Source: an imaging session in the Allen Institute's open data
# Different neurons answer a familiar picture during slow pupil waves

Three times in one hour, the pupil of a running mouse swelled to about 1.7 times its starting diameter, stayed wide for minutes, and shrank again. The screen kept showing the same eight pictures, and the mouse kept running at nearly the same speed. In its primary visual cortex, however, the set of responding neurons changed. One of the most dependable cells went from answering 81% of flashes of its favourite picture to answering 5%. Another, almost silent until then, began to answer every one of the eight pictures. When the pupil narrowed, both returned to their old habits. The mouse caught nine in ten picture changes in either state, though it guessed more during the waves.

Running and a wide pupil usually arrive together, and are usually thought of as strengthening visual responses. In this session they came apart. Several of the strongest responses in this patch of cortex needed running, yet vanished when the pupil was at its widest.

## The circuit and the experiment

The recording follows 157 excitatory neurons in layer 2/3 of primary visual cortex, 175 micrometres below the surface, in a 111-day-old female mouse. Such cells combine visual input from layer 4 with local excitation, inhibition and signals about the animal's state. They send the result to higher visual areas.

The cells made the calcium indicator GCaMP6f and were imaged 31 times a second. Signal sizes below are percentage rises in fluorescence, with the glow of the surrounding axons and dendrites, the neuropil, removed. An "event" is a calcium rise taken to mark firing. Single spikes often go unseen, so a quiet cell need not be wholly silent.

A picture flashed for 250 milliseconds every 750 milliseconds, and the mouse earned water by licking when the picture changed. Early licks postponed the change, so pictures came in long runs. About 4% of flashes were left out. Five minutes of grey screen came before and after the hour of work, followed by ten showings of a 30-second film. A faint trace of screen light in the recording confirms picture timing to within one imaging frame.

The mouse knew these pictures from 12 earlier sessions. It was fast and impulsive, and ran about 1.5 kilometres during the task. In the first 55 minutes it caught 136 of 150 changes, typically licking after 279 milliseconds. It also licked at about 20% of unchanged flashes, and at 31% of those that came when a change was possible. It then largely gave up.

## 1. During the waves some cells fall silent and others switch on

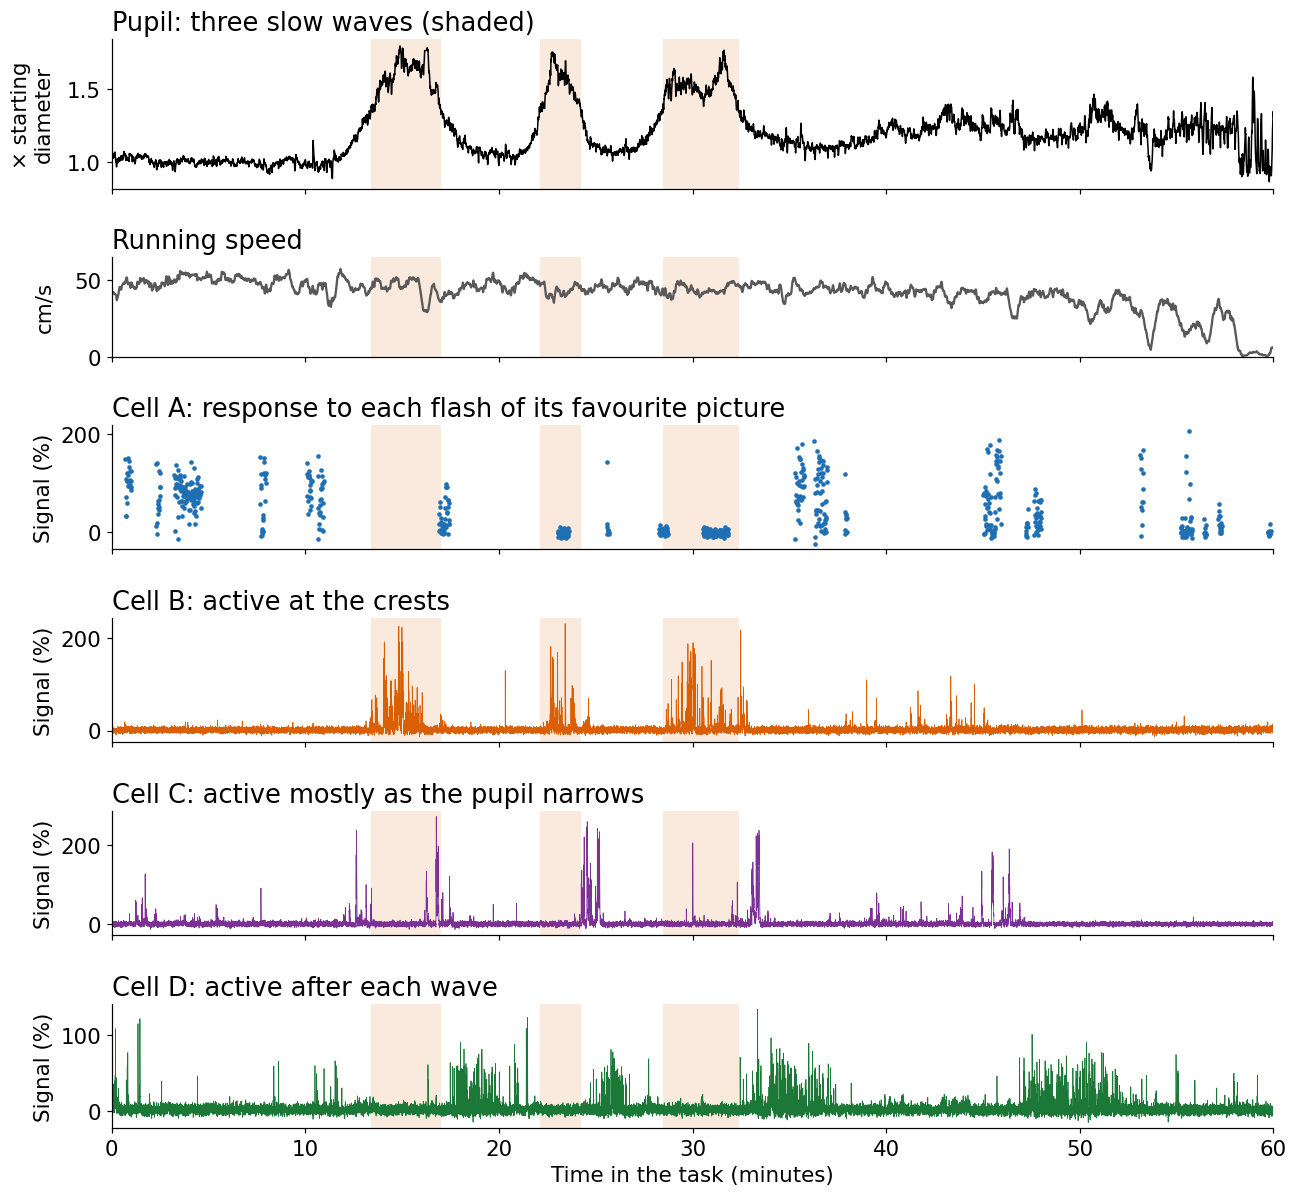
The waves crested near minutes 15, 23 and 32. Each held the pupil above 1.35 times its starting diameter for two to four minutes. "Wide" below means these periods. "Narrow" means under 1.15 times, within the same first 38 minutes. Running averaged 44 centimetres per second with the wide pupil and 47 with the narrow one.

Cell A shows the loss. It had an event on 81% of 325 flashes of its favourite picture with the pupil narrow, and on 5% of 175 with the pupil wide, nearly all shown in the last two waves. After the last wave it recovered to 72%. Cell B did the opposite, going from 1% of all flashes to 24%, and it did so in every wave. It remained a visual cell, with no events when a flash was left out.

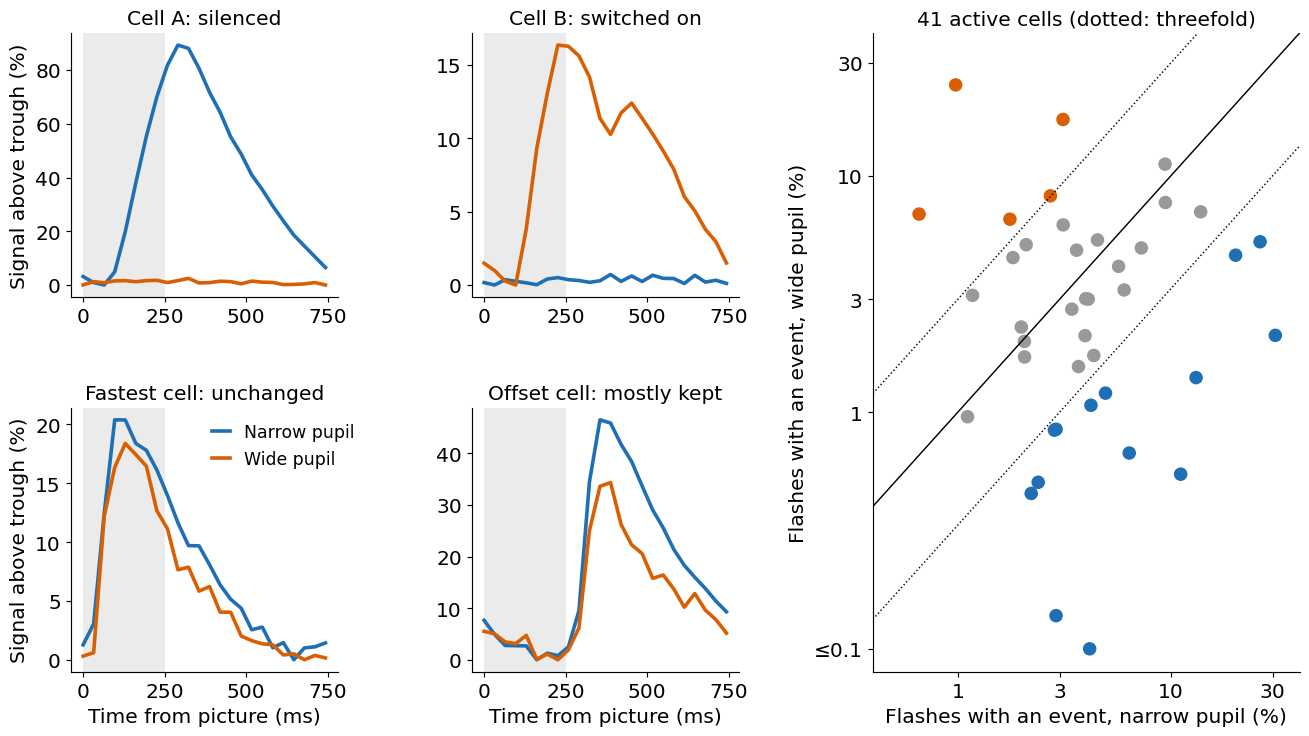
The exchange was widespread. Of 41 cells active enough to compare, picture for picture, 14 fell more than threefold and five rose more than threefold. Sliding the waves to arbitrary times typically produced three such cells, and never more than 14, against the 19 seen. Across all cells, the chance of an event per flash fell by 29%. The neuropil's response to a flash fell by nearly half. Rising and falling cells were intermingled in the tissue.

Ordinary explanations account for little of this. The cells' changes were almost identical during fast running alone (correlation 0.98) and largely the same at matched eye position (0.78). Drift of the focus fits poorly, because the effect came and went repeatedly while a typical cell's resting brightness differed by under 1% between states.

Two mechanisms are plausible, and both could be at work. One is chemical. Long dilations are known to accompany sustained activity in the axons that release acetylcholine in cortex (Reimer and colleagues, Nature Communications, 2016). A shift in such input could strengthen inhibition onto some excitatory cells while freeing others. The other is optical. At a crest the pupil had about three times its starting area, and light level is known to alter the balance of rod and cone signals reaching this cortex (Rhim and colleagues, Scientific Reports, 2021). What set off the waves is unknown.

## 2. Some cells mark the stage of a wave

Each wave left a recognisable pattern in the population. A readout built from two waves tracked the pupil through the remaining one, with correlations of 0.81 to 0.84.

A few cells took turns. Cell B was active at the crest, cell C burst mainly as the pupil narrowed, and cell D then stayed active for minutes. At the same intermediate pupil size, cell D had events on 4% of flashes while the pupil was widening and 24% while it was narrowing. That difference held in two of the three waves.

The order B, C, D appeared a fourth time between minutes 43 and 50, when the pupil made only a modest swell. Near minute 51, with the mouse running more slowly, the pupil matched that swell. This time cell B stayed silent and cell D kept firing. In this later period, when the pupil varied only a third as much, the readout's correlation fell to 0.17.

Cells governed only by the light entering the eye should behave alike at the same pupil size. These did not. My guess is that they follow an internal cycle lasting roughly ten minutes, which the pupil reflects imperfectly. Slow adaptation in the retina could also give the cells a memory of the wave. The sequence rests on a handful of cells picked out after the fact, so it is less secure than the exchange itself.

## 3. The strongest slow responses collapse, yet the mouse still catches changes

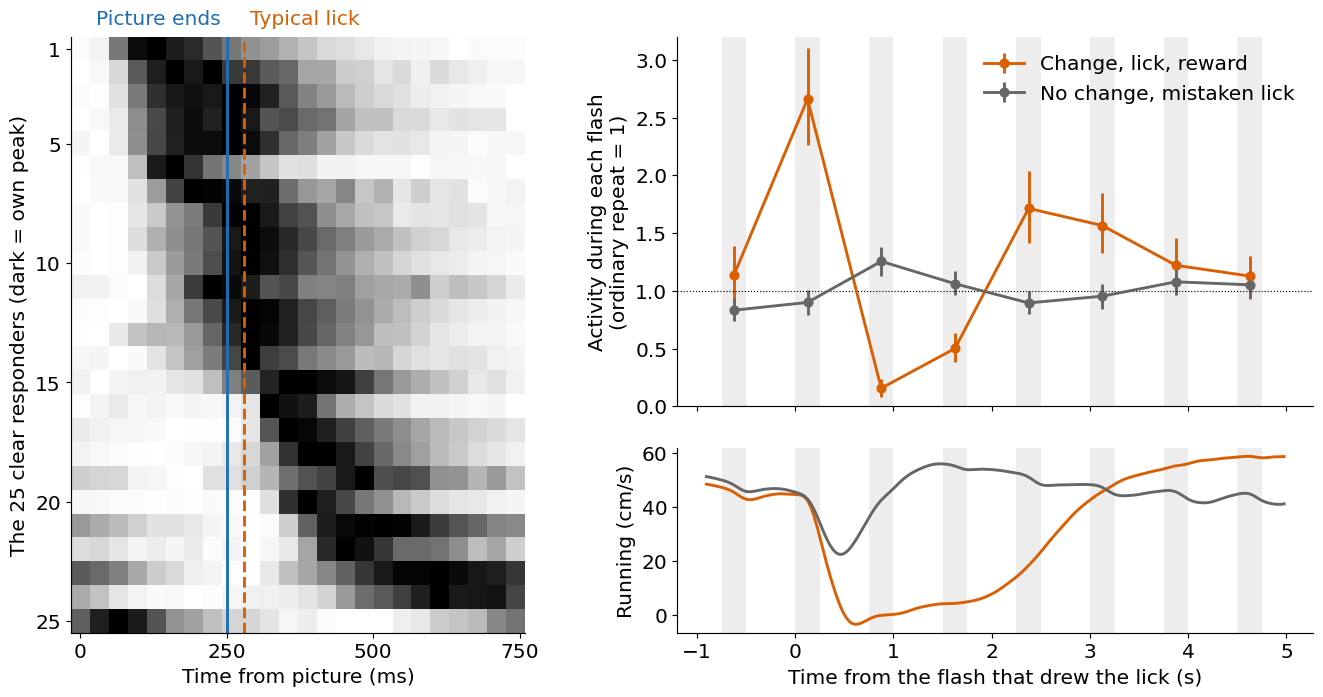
Only 25 cells gave a clear response to the flashes, meaning an average swing of more than 5% for at least one picture. Each had its own timing, as the left panel shows. Fifteen reached half their peak while the picture was on or just as it ended, the fastest at 59 milliseconds. Nine rose only after the picture had gone, at about 310 to 440 milliseconds. The remaining cell built up through the grey gap. The nine offset cells rose after the mouse's typical lick, so their response to a change came too late to trigger it.

Four strong cells that rose slowly during the picture, at 160 to 200 milliseconds, kept just 1 to 12% of their response in the waves. Three fast cells, rising within 100 milliseconds, kept at least 73%, and four strong offset cells kept at least 65%. Across all 25, however, timing did not reliably predict a cell's fate. A fifth strong offset cell lost nearly everything, three weaker fast cells lost half or more, and two slow cells, including B, switched on.

The neuropil does suggest that the local response became briefer. It kept most of its rise over the first 150 milliseconds, but lost about half or more of its signal at the picture's end, in every wave. The surviving responses may ride on the brief, strong volleys that arrive when the screen changes. Slow calcium rises probably reflect sustained firing, which could be the first to fail if inhibition grew or the retina's signal shortened.

The loss made the pictures harder to tell apart from these cells. A readout trained with the pupil narrow named the picture on 62% of new narrow-pupil flashes but only 39% of wide-pupil flashes, where chance is 12.5%. Training on both states raised the latter only to 43%.

The mouse caught 18 of 20 changes with the pupil wide and 52 of 58 with it narrow. Its correct licks came about 25 milliseconds sooner, a marginal result. But its mistaken licks rose in all three waves, from 19% to 29% of unchanged flashes, and from 28% to 47% when a change was possible. The steady catch rate may therefore hide poorer discrimination. Still, the mouse did far better than guessing without the largest responses in this small patch. The surviving responses, or cells elsewhere, were enough.

## 4. A change excites the cells, and stopping to drink shuts many down

A change that the mouse caught evoked 2.7 times the activity of an ordinary repeat of the same picture, counted over the first 280 milliseconds (right panels above). Even so, only about three cells had an event, against one or two on a repeat. Such enhancement is standard in this task and probably reflects fresh inputs that have not yet adapted. Flashes that drew a mistaken lick evoked 0.9 times the usual activity, so those errors did not come with a false change signal here.

The very next flash was nearly ignored. By then the mouse had braked from about 45 centimetres per second to a standstill and was drinking. Activity, measured from events, fell to 16% of an ordinary repeat (95% interval 8 to 23%). It recovered to 50% on the following flash, then overshot to 170% as the mouse set off again. The eye stayed open and the pupil barely changed at the moment of deepest suppression.

Adaptation alone fits poorly, because responses grew again while the same picture kept repeating. Licking alone fits poorly too. After a mistaken lick the mouse slowed only briefly, and the next response was 125% of normal. Stopping probably explains part, since locomotion is well known to raise visual responses in this cortex. Late in the session, standing still without licking cut activity to 30%, while running in that period left it at 92%. But about 20 unrewarded stops in the first 55 minutes, mostly with licking, left it at 60 to 90%. Reward or drinking probably adds a suppression of its own.

The cells that suffered were only partly those lost in the waves, and across the 25 clear responders the two losses were barely related. During drinking the fastest cell kept 75% of its response and three strong offset cells kept at least 78%, but another fast cell that withstood the waves was silenced. The four strong slow cells were vulnerable to both. Together they fell to about a fifth or less during drinking and unrewarded stops alike. They appear to work best with the mouse running and the pupil not too wide.

## 5. Cells that barely answer the pictures answer the film

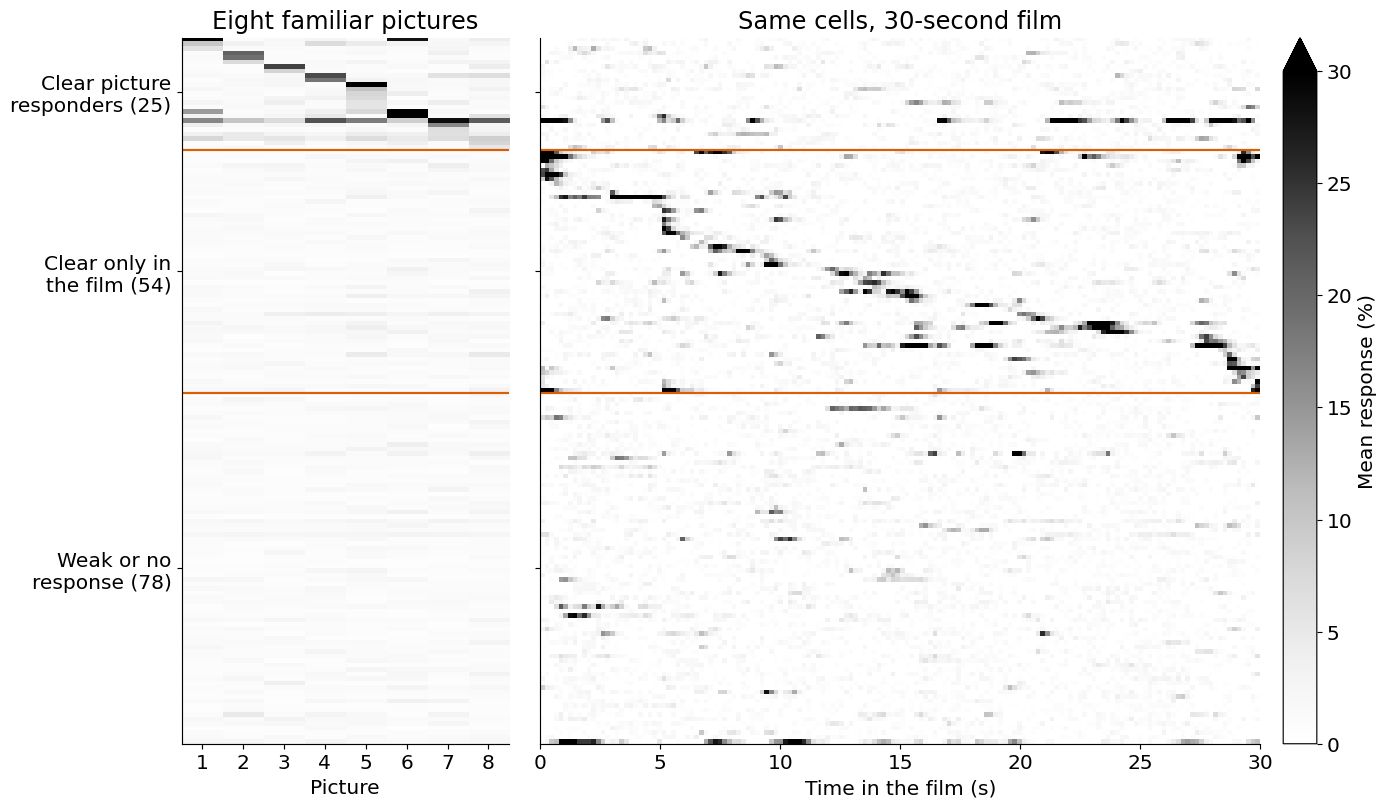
The familiar pictures engaged very little of the circuit. In a typical flash cycle, three of the 157 cells had an event. Only nine cells had events on more than a quarter of the flashes of their best picture. Eighteen of the 25 clear responders cleared the 5% mark for just one picture. Together the 25 identified the picture on 52% of flashes, nearly matching the whole population's 54%. The other 132 cells managed 28%, so they carried some information, but thinly.

The film showed that many of those quiet cells could respond well. Sixty-one cells gave a repeatable response above 5%, and 54 of them were not clear picture responders. The overlap of seven is close to the ten expected by chance. A cell's response to the pictures, seen while running, said nothing about its response to the film, seen mostly at rest (rank correlation 0.03).

The 132 quiet cells raised their event rate from 1.0 per minute in the task to 3.9 in the film. Rest does not explain the rise. During stillness alone, these cells had 2.5 events per minute in the film and 0.9 on the grey screen just before.

The likeliest reason is narrow tuning. Eight still pictures seldom contain the feature a given cell needs, whereas a film supplies hundreds of frames and motion. Familiarity may contribute, since familiar pictures are known to recruit fewer excitatory cells than new ones in this task (Garrett and colleagues, eLife, 2020). This session had no new pictures with which to test that.

Thirty-eight cells, about a quarter, had neither a repeatable film response nor a flash response as large as 2%. Most were plainly alive, with a median of 17 large calcium transients in 75 minutes. They were somewhat dimmer than the rest, so weak responses could have been missed. Cells that never fired are unlikely to have been detected at all, and the true quiet fraction is probably larger.

## 6. Large transients are rare, and one cell owns the largest

The session held about 12,500 calcium transients that stood far above the noise. A typical one raised fluorescence by 50% and lasted about a third of a second at half height. They were shared very unequally. The median cell produced 25 during the hour of work, and 13 cells produced half the total.

One cell was in a class of its own. It made 228 of the 298 transients that exceeded 300%, and its largest reached about 800%. It was the strong offset cell lost in the waves: its events became about five times rarer, returned in a bout after each wave, and grew persistent late in the session. Counting events by size, it supplied 2% of all activity on the opening grey screen, 47% in the last ten minutes of the task, 57% on the closing grey screen and 10% in the film. The population comparisons around changes and licks above leave it out.

This may be a strongly bursting cell gated by the animal's state, or a cell becoming abnormally excitable. Some mice carrying this indicator gene have widespread epileptic-like discharges (Steinmetz and colleagues, eNeuro, 2017). Nothing so widespread appeared here: up to the film's end, no more than 27 cells had events within the same fifth of a second.

## 7. The two cells that mark a missing flash

Only two cells clearly increased their activity when a flash was left out. The stronger was the cell that normally built up through the grey gap. It had events on 32% of omissions against 11% of ordinary flashes, and its signal kept climbing until the next picture cut it off.

That could look like surprise, but this cell also fired about 20 times a minute on the long grey screens, against 11 during the task. It more probably prefers a blank screen and is inhibited by pictures. Electrical recordings in the same task likewise found that firing in visual cortex simply continues its ramp through an omission (Nitzan and Buzsáki, Science Advances, 2025).

The flash after the gap mattered more. It evoked 1.4 times the usual activity, as expected if inputs recover during the longer pause. The mouse licked at 59% of these flashes, although the picture had not changed, and at only 4% of the gaps themselves. The response here was about as large whether or not it licked, so its size did not predict the error.

## What this session adds

These results come from one imaging plane in one mouse, with three full waves and no manipulation of the circuit. Within those limits, they show that a well-learned picture does not have a fixed set of responding cells in layer 2/3. A few fast and offset cells report it through large swings of state. Several of the strongest cells report it only under the right conditions, and lose most of their response within a second of stopping to drink or for minutes during a wave. Holding the pupil at a fixed size while the waves continued would show how much of this exchange begins in the eye and how much in the brain.

